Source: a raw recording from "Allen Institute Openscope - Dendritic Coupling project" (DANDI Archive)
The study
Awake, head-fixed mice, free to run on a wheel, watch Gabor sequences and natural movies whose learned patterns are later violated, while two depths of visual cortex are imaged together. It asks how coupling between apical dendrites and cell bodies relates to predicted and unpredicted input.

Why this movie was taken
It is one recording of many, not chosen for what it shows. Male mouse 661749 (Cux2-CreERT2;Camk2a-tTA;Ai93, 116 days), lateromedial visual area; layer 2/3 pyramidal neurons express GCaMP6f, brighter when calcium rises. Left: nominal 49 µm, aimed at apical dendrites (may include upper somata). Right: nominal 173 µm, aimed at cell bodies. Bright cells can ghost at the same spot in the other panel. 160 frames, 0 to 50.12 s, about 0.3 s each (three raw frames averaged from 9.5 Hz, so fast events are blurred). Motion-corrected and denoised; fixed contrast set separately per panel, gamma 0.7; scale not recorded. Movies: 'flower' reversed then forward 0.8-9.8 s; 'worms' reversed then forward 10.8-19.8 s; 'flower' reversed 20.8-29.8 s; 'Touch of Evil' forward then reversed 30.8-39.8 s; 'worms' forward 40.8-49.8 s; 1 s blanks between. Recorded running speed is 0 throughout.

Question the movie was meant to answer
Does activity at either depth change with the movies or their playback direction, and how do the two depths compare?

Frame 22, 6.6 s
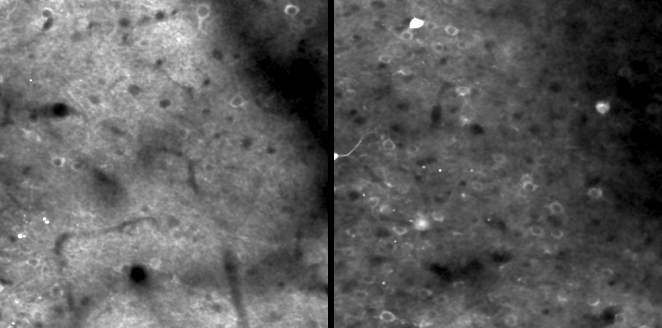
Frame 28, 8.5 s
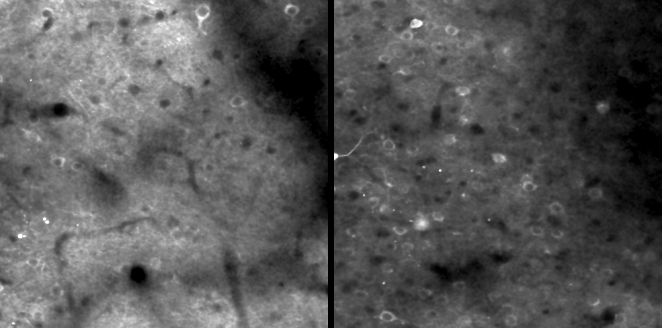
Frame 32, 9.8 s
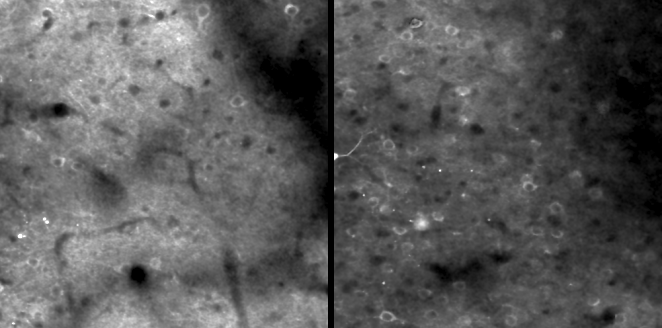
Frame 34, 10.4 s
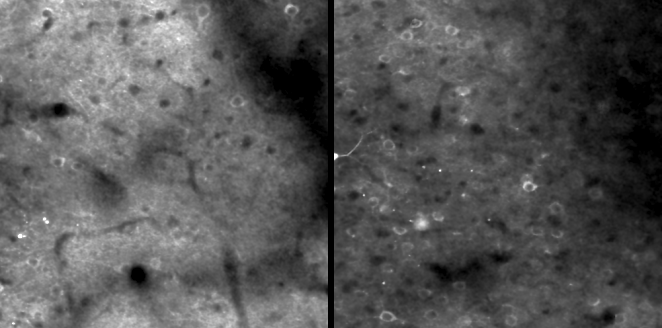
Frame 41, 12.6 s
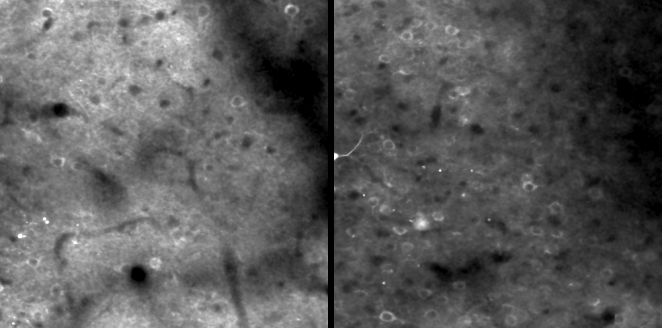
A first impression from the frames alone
One neuron fires about 6 s after block onset in three blocks and two different movies. Seen: the vessel-shaded soma is bright at 6.6-7.3 s, 26.2-26.8 s and 36.9-37.2 s. With listed onsets at 0.8, 20.8 and 30.8 s, these fall about 5.4-6.5 s into 'flower', 'flower' again and 'Touch of Evil'. Neuropil also rises at a similar delay in the first and third of these blocks, and three deep somata brighten at 46.0-46.7 s in the last block. The notes read the 'flower' recurrence as possible scene locking, but the same cell at the same delay in another movie suggests time since onset, a shared segment boundary inside the blocks, or a slow rhythm entrained by the 10 s cycle. Inference only: the delay was picked after seeing the data, and neuropil was low at that delay in the first 'worms' block.

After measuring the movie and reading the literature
One neuron's 6-second timing could be chance
A visual-cortex neuron really did light up about six seconds into three of five film clips, but it stayed silent in the other two, a search of this many cells would turn up such a match by chance roughly one time in four, and no other recording showed a shared rise at that delay.

What cannot be tested comes first: five blocks, no full session, no within-clip switch time and no pupil or face signal. The cause of the events below is therefore inferred.

What is seen is sound. One layer 2/3 cell body in the lateromedial visual area, in the shade of a surface vessel, flares in three of five clips, peaking 6.45, 5.99 and 6.39 s after the start of 'flower', 'flower' and 'Touch of Evil'. It is silent in both 'worms' clips. The flares are soma-shaped and not made by lateral drift or saturation. A slight defocus during two of them is not excluded, but would not brighten one soma many-fold.

Does the cell mark time since onset? The evidence leans against it. One of 84 separate deep spots shows a three-clip match within 0.65 s, and random placement yields at least one in 27% of shuffles, between 17% and 48% as the tolerance goes from 0.5 to 1 s. The 1% figure for this cell alone ignores that it was chosen because it matched.

Some measurements favour the reader. Other deep spots are more active at 5.4-6.3 s, above the block mean in all five clips (P 0.03 over windows), though chiefly in the first, and several somata do rise near 46 s. Yet 0 of 5 other movies show this rise, and neuropil is not reproducible between blocks.

The cell does not act alone. It follows neuropil even far away (r 0.46), although three other neuropil peaks carry no event. Its companions differ by film. Without the cell, the two 'flower' clips agree best at zero shift; 'flower' and 'Touch of Evil' do not agree at this delay. Five spots recur between the 'flower' clips against 2.65 expected (P 0.085). This is a hint of scene response plus a separate, briefer transient in 'Touch of Evil'. It is weak: one pair of clips, rank 2 of 31 after dropping the two main spots, and an unrelated pair also ranks first.

The ingredients are known. Visual cells commonly have several fields per film, even in immobile mice (PMC10619982); V1 cells fire in brief episodes with varying gain (PMC8397750); V1 neuropil fluctuates coherently over wide distances (PMC5519560). No paper for this dandiset was found. Nothing new is established; a whole-session alignment would settle the remaining 5% case.

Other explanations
(a) 'Flower' content response plus an unrelated 'Touch of Evil' response: about 45%, inside the best explanation. For: zero-shift match, (23,80) and (297,226) recur in both 'flower' blocks; the two 'worms' blocks also share 3 spots (0.96 expected, P=0.052). Against: one pair of blocks; overlap P=0.085; rank falls to 2 of 31 on dropping the two main spots, or in the worst leave-one-out; the rank measure is weak, since 'worms' vs 'Touch of Evil' also ranks 1 of 31 with r -0.01; (23,80) also fires at 0-2.8 s and 15.4-15.8 s; if block 1 turns forward before 6 s, its scene there differs from block 3.
(b) Shared state transients that happened to fall at that delay: about 30%, inside. For: neuropil coupling at both depths. Against: neuropil peaks at 14.5, 44.1 and 46.3 s carry no cell event, so state alone is not sufficient.
(c) Time since onset or 10 s rhythm: about 8%. For: lag similarity, population count P=0.03. Against: 0 of 2 'worms' blocks, different companions in 'Touch of Evil', neuropil between-block r negative (-0.08, -0.13; P 0.75-0.88), 0 of 5 other movies.
(d) Shared segment boundary near 6 s: about 7%. Against: block 3 is listed as reversed throughout; the two-direction 'worms' block shows nothing. Switch time not recorded.
(e) Motion, defocus, crosstalk or saturation making the cell events: about 2%.
(f) Other: about 8%.

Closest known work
Nearest: PMC10619982 (opened, passages): nearly all visual neurons tested have several movie-fields (V1 about 10, AM-PM about 6), also in immobile mice. Same: one cell active in several film segments. Differs: spiking units, V1/AM-PM, one film. Left as new: nothing established; only a single lateromedial layer 2/3 example.
PMC8397750 (opened, passages): V1 L2/3 episodes of about 0.6 s, fixed in movie time, variable in gain. Differs: V1, one movie, 30 repeats.
PMC5519560 (opened, passages): V1 neuropil fluctuations coherent over at least 200 um, partly stimulus-independent. Differs: V1, gratings.
PMC10849505 (opened, passages): temporally specific L2/3 V1 activity around learned sequences. Differs: trained image sequences with grey gaps, not films.
PMC13496207 (opened, passages): intrinsic ramps over 0.5-2.5 s intervals. Differs: far shorter than 6 s.
PMC10860604 (opened by keyword only): Gabor pattern violations.

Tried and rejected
Lateral motion, saturation and same-spot crosstalk as cause of the cell events. Mirror-time match in the 'flower' pair: none (r -0.13). Neuropil locking near 6 s: none in six movies; the same test does flag one movie at 0 s (rec_15984194, partly its initial decline), so it can register alignment. Shallow plane: 0 three-way matches among 167 peaks. Following the cell across sessions: shifts of 4-7 px found, identity not secure. 
Processing: averaging three raw frames, denoising and fixed contrast blur timing by about 0.3 s and clip little; they could not create three events at matching delays. The 50 s excerpt is the main limit: it gives five blocks, and the delay was chosen from them.

